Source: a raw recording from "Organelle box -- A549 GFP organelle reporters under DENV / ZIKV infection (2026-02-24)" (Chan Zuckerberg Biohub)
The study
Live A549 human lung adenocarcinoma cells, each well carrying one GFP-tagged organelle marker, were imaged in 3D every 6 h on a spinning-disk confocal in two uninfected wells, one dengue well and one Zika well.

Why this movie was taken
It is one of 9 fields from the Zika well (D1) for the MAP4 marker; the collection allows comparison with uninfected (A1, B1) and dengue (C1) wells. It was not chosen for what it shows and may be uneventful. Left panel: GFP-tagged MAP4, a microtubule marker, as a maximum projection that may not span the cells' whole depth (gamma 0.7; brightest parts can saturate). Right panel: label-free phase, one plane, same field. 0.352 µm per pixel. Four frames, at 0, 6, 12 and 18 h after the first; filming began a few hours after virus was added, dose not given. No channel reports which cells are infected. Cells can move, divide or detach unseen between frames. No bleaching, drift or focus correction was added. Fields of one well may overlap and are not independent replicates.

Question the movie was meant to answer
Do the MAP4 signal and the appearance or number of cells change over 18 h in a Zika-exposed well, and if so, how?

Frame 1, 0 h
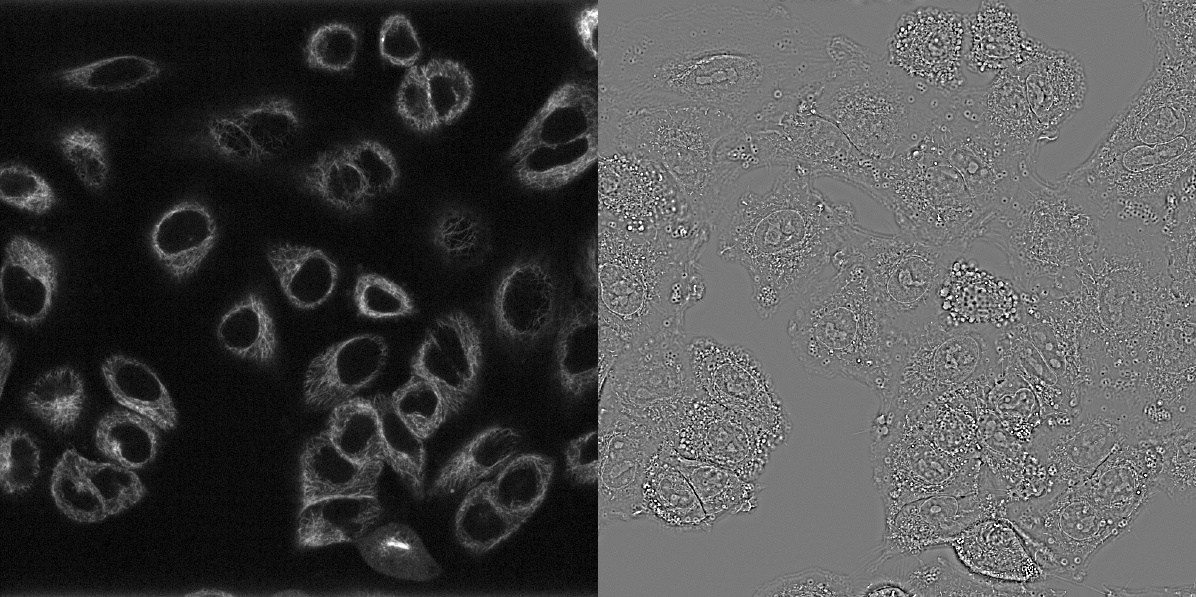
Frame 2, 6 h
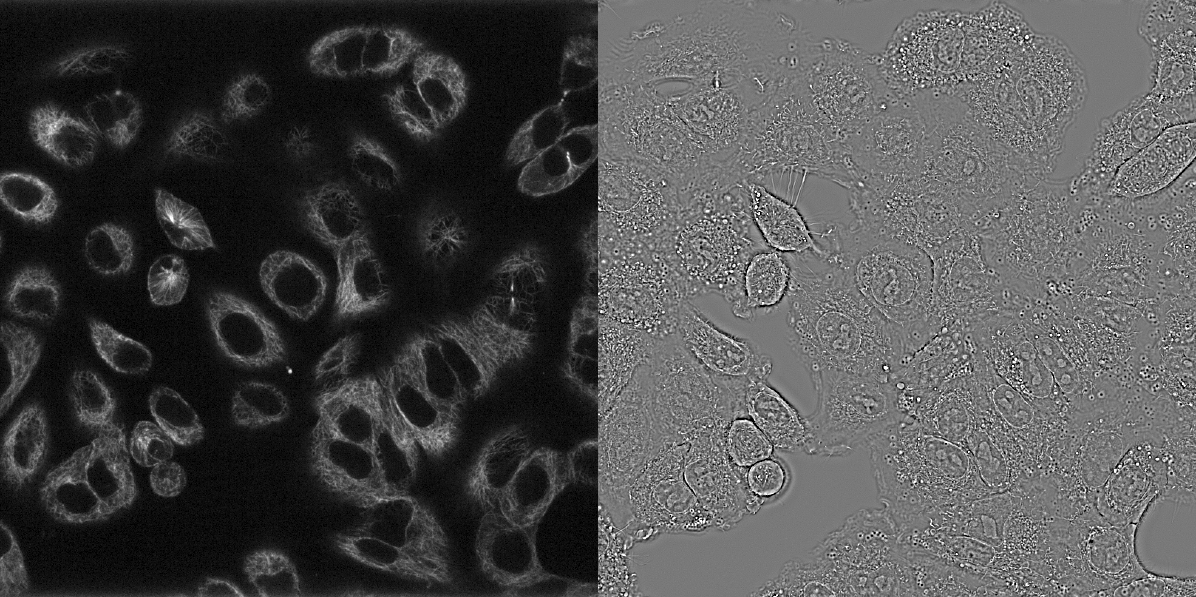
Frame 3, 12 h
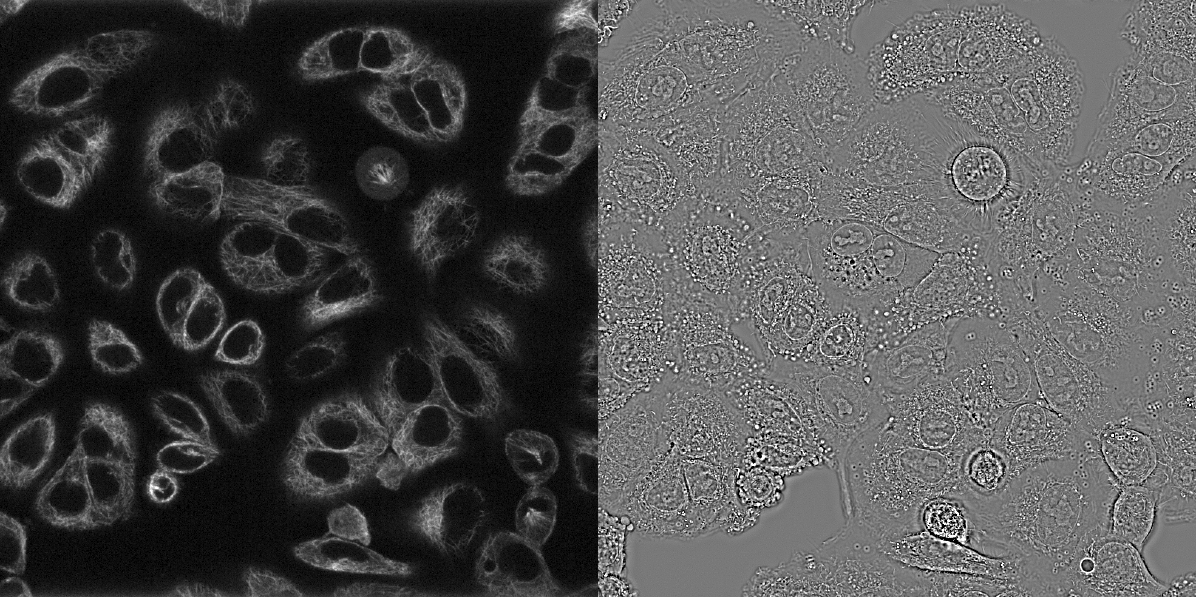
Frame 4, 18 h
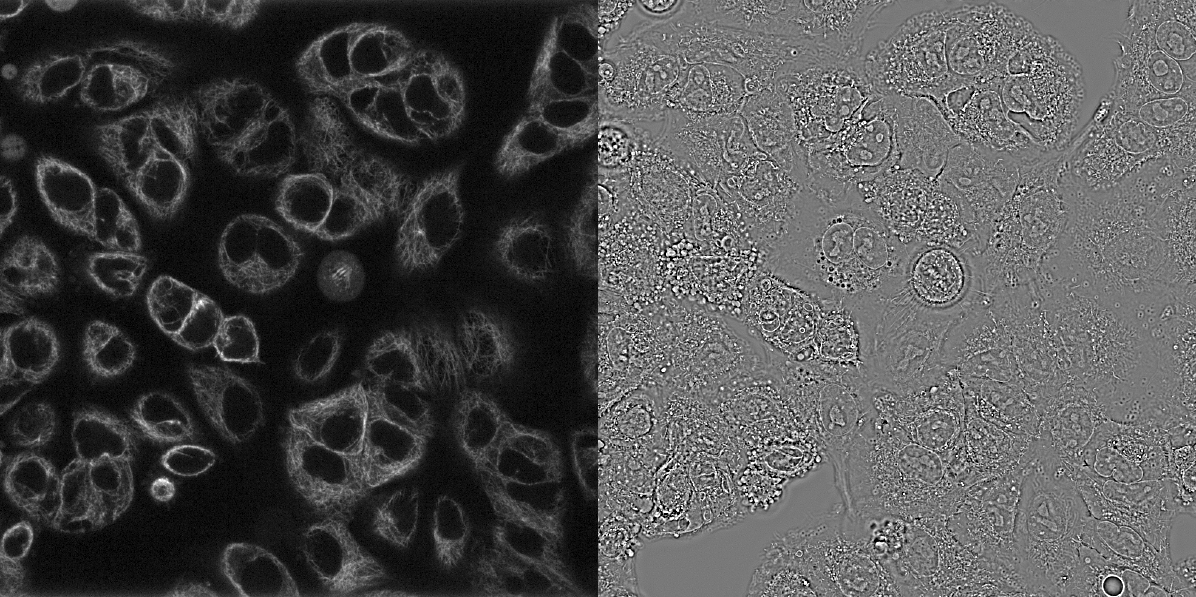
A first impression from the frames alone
One apparently traceable cell goes from a one-sided MAP4 array to an indented nucleus and then to hooked filaments inside an emptied ring. A MAP4 outline stays at nearly the same place at 6, 12 and 18 h, so it is probably one cell. At 6 h its array is dense on one side of a round MAP4-free space. At 12 h a bright band on that side cuts the space into a bean. At 18 h the outline is a thin ring with thick, curved filaments projecting into the interior. A growing body beside the nucleus would give this order. In other work, Zika replication membranes gather beside the nucleus inside a microtubule cage. A vacuole, a folding nucleus or early death would look similar, and no marker identifies infection. A sequence in one cell is stronger evidence than a count of indented outlines at 18 h.

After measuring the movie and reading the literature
Bent nucleus, then hooked filaments; infection unproven
In a dish exposed to Zika virus, one cell's nucleus appeared to be dented by microtubules by 12 hours and a ring with hooked filaments lay there at 18 hours, but it cannot be shown that the ring is the same cell or that it was infected.

First, what cannot be tested: there is no infection, ER or nuclear label, no z-plane and no frame between 12 and 18 h. The claim is one candidate cell, followed credibly for one of two intervals.

The shapes are real. At 6 h a small cell at (110,250) has its MAP4 mesh on the right of an oval dark space; at 12 h a bright band on that side makes the space a bean; at 18 h an outline about 16 px lower is a ring with thick hooked filaments from the right. Phase shows nucleolus-like texture in the space at 6 and 12 h, so it is probably a nucleus; at 18 h granules hide any nuclear edge.

From 6 to 12 h, place, side and granules agree. From 12 to 18 h a second outline across a straight border could be the heir or a sister. MAP4 content goes 168, 108, 280, but another cell fluctuates almost as much. 'Emptied' is not supported: MAP4 rises and granules fill the cell.

The dent is ordinary. In shuffled, label-hidden crops at 18 h, beans or notches were 8/40 in the Zika well and 5/40 in uninfected wells; uninfected cells also show one-sided arrays and beans at 6-12 h. The hooked ring is different: 8/40 against 0/40, and 4/33 against 0/40 without crops I had already seen; it occurs in all three Zika fields. MAP4-free spaces are also more irregular there at 18 h (median solidity 0.898 v 0.938), not at 0 h. Against this: one Zika well, possibly overlapping fields, one informed scorer, more crowded controls, overlapping field fractions of marked interior filaments, and a dengue field also irregular at 18 h (0.38 below 0.85). A limited-depth projection or a change of cell height could produce part of it.

The proposed biology is in print. In infected astrocytoma cells the ER condenses beside a bean-shaped nucleus with microtubules around it and at its core (PMC8699624); A549 cells form one-sided clusters within a microtubule cage (PMC13288479). What is left is a hooked-ring form in this one well, of unknown cause.

I commit to a Zika-type perinuclear compartment at 45%, an ordinary dent plus a change of cell at 30%, nonspecific vacuolation or early damage at 20%, projection at 5%. Infection and a growing body are inference; none is visible at 12 h. Z-planes, 10-15 min frames, a nuclear dye and a viral stain in A1, B1 and D1 would decide.

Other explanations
(1) About 30%: an ordinary one-sided microtubule array denting a nucleus, then a neighbour or daughter read as the same cell. FOR: beans or notches in 5/40 uninfected outlines at 18 h; one-sided array (uninfected2_1 ~240,135, 6 h), bean (~240,150, 12 h) and notch with bright focus (uninfected1_5 ~220,148, 6 h); abutting outline at (109,219). AGAINST: it does not explain the hooked form, 0/40 uninfected.
(2) About 20%: vacuolation, compression or early death without a specific viral compartment. FOR: dense bright granules and phase contrast at 18 h; phase crescents or clefts beside similar rings in ZIKV_2, possibly vacuoles or cell-in-cell. AGAINST: MAP4 not lost, cell attached; granular cells also occur uninfected. It can coexist with infection and would also give 8/40 v 0/40.
(3) About 5%: projection. A limited-depth maximum projection could place filaments from above or below an undeformed nucleus into the ring, and a change of cell height or focus would change the ring form; z-planes are needed. Saturation is excluded as cause.

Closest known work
Nearest: PMC8699624 (opened): Zika in SNB19 astrocytoma cells; viroplasm beside a nucleus 'typically distorted into a concave bean-like shape', mature in 23% of infected cells at 12 h and 79% at 24 h, microtubule cage around it and a cluster at the core. Same: one-sided dent, order, microtubules beside the nucleus. Differs: infection and ER marked; other cell line; mostly fixed plus short EB3 movies. Left as new: at most the hooked-bundle ring form in live A549, and one cell followed over 6 h steps, neither tied to infection here.
PMC13288479 (opened): A549; Zika vesicles cluster at the MTOC, vesicles and nucleus in a microtubule cage (citing earlier work); fixed, immunostained.
PMC10766649 (opened): tubulin cage-like and perinuclear in Zika-infected cells at 24 h; notes a U2OS study with no apparent tubulin change.
PMC10754076 (opened): live Zika ER clusters merge beside the nucleus, insensitive to nocodazole; passages read do not follow microtubules or nuclear shape.
PMC13517270 (opened): Zika NS3 compartment; no match for the indentation terms.
PMC8014196, PMC12863304 (not opened): nucleus-cytoskeleton mechanics in uninfected cells.

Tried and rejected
First void segmentation missed the target, counts not used. The second found it at 6 and 18 h but included gaps between cells; restricted to 400-2000 px in a check (a check failed on a code error), which still missed the target at 6 and 12 h. The a check gallery, filtered for contrast, excluded the hooked rings; hand-picked panels (one landing on background) are illustrative only and were replaced by shuffled scoring. Seven crops there were recognised, all from the Zika well, the target being one; both counts are given. Integrated MAP4 as identity test: not decisive. Phase-panel registration: spurious shifts over 80 px, not used.

